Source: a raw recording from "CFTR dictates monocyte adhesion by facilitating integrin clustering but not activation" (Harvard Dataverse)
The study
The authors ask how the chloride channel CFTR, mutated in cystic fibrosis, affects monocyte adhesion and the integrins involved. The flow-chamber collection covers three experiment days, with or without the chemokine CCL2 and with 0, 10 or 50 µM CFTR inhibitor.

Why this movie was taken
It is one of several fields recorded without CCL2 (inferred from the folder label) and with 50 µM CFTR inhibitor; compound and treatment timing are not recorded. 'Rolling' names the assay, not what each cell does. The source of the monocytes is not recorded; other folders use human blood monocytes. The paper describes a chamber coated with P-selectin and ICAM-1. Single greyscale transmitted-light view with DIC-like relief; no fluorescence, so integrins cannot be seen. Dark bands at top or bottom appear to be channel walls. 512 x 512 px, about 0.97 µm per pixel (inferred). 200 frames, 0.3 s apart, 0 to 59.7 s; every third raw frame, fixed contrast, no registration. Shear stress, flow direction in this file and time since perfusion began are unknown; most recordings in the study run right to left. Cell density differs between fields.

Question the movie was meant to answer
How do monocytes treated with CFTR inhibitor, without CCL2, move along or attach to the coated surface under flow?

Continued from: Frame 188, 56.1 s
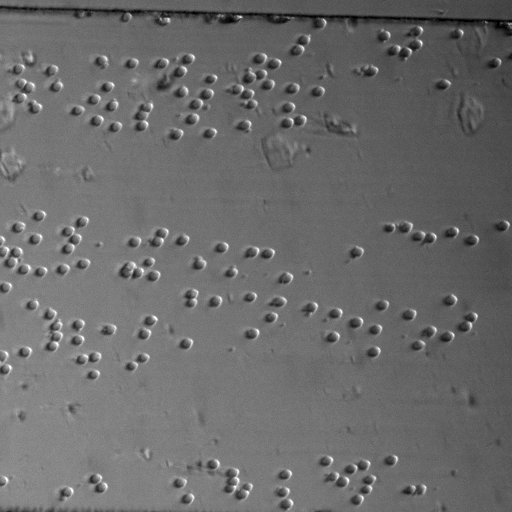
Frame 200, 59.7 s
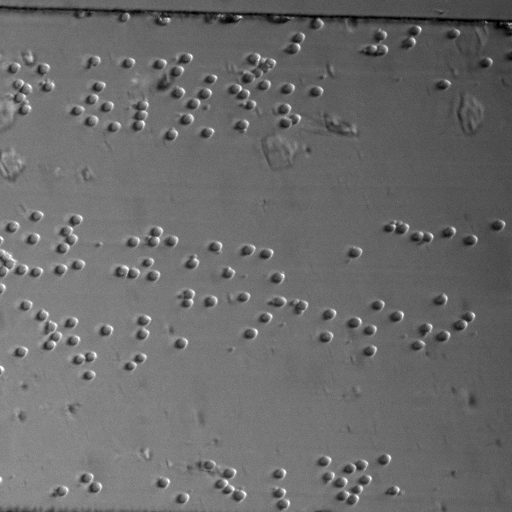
The monocytes end the recording as they began: mostly creeping at about 1–2 µm/s, with bonds failing and re-forming. The particle-carrying cell left unresolved at 56.1 s was recaptured, but only briefly. It stays until 58.8 s with no cell touching it, presumably on P-selectin alone, is blurred and moving at 59.1 s and is gone by 59.4 s. A similar clump then lies on a far-wall cell about 90 µm downstream, but I cannot tell whether the cell came with it.

Contact with a neighbour also fails as a lasting hold: the cell overlapping a roller in the mid-channel cluster has left by 56.7 s. Near the opposite wall, a pair's rear cell swings alongside its partner, blurs past it at 58.5 s and is braked in the next cluster by 59.1 s, about 50 µm on.

The lone upstream cell has held for 59.7 s and one mid-channel cell has drifted only about 2 µm. Integrin anchoring is plausible for both, but they stay round and nothing here reports integrin state. Arrest remains rare, and no cell visibly spreads. This field alone cannot show what CFTR inhibition contributes.

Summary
Monocytes on a P-selectin and ICAM-1 surface stay in slow rolling for the whole minute. Moving cells tracked from start to end advance a median of 65 µm (mostly 30–100 µm), about 1.1 µm/s, which fits PSGL-1–P-selectin bonds renewing at the front as they break at the rear; brief integrin bonds may add drag. When bonds fail together, cells skip tens of micrometres, then rebrake or leave. Examples are skips at 14.4–15.0 and 55.8–56.1 s (identities inferred) and losses at 33.6–33.9 and 58.8–59.4 s. New cells are captured throughout, often just downstream of bound ones (18.0, 31.8, 34.5 s), but sometimes with no neighbour touching (44.1 s). Some apparent arrivals are rear cells crossing their own neighbours (33.0, 45.0 s). Unequal braking keeps reshaping groups.

The lone upstream cell holds throughout, moving less than 1 µm. A mid-channel cell drifts only about 2 µm over the whole minute and a small far-wall cell about 5 µm. None visibly spreads.

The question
Partly. In this field, monocytes given 50 µM inhibitor without CCL2 are captured and mostly roll slowly; prolonged holding is uncommon, and no spreading is seen. Positions at 0, 15.0, 29.7, 43.8 and 59.7 s show this best. The frames around 15.0, 18.0, 51.0–51.3 and 58.8–59.4 s show skipping, capture and release, although fast moves between frames leave some identities uncertain. Alone, the movie cannot show whether CFTR inhibition changed rolling or arrest, or which integrins act.

Fields from the same day, tracked the same way, give context. A second inhibitor field without CCL2 also rolls at about 1.1 µm/s, and two untreated fields without CCL2 at about 1.7 and 2.0 µm/s; all four have few stationary cells. With CCL2, about 83% of tracked objects are nearly stationary in an uninhibited field but about 13% in a 50 µM field. So scarce arrest without CCL2 is not specific to inhibited cells; a large difference appears only with the chemokine. That fits reported work in which CFTR-deficient monocytes cluster integrins poorly and adhere less, although their integrins still activate (PMC13685610). One or two fields per condition, unequal cell density and unknown shear make this suggestive only; the slower rolling with inhibitor needs more fields and known shear.

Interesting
1. A few cells hold or barely creep for the whole minute without added CCL2 or visible spreading. They may carry already active integrins, or sit on dense P-selectin or debris. Selectin signalling is another candidate: PSGL-1 ligation raises β2-integrin adhesion to ICAM-1 in HL-60 cells (PMC3849276). Holding is clear for the lone and mid-channel cells; the cause is uncertain. Block LFA-1, Mac-1 or ICAM-1, and stain for active integrin.

2. Bound monocytes seem to help capture others on their downstream side, by contact braking, disturbed flow or L-selectin–PSGL-1 bonds, which are known to support secondary tethering of human monocytes (PMC6527602). Moderately sure of the pattern, unsure of the mechanism. Compare landing sites with randomised positions, vary cell density, and block L-selectin on cells over the P-selectin surface.

3. Small attached clumps move between cells (about 36–38 and 40 s), possibly platelets that could bridge monocytes or alter their adhesion. Hand-over is likely, platelet identity a guess. Label CD41, deplete platelets and compare the rolling speed and skipping of cells with and without particles.

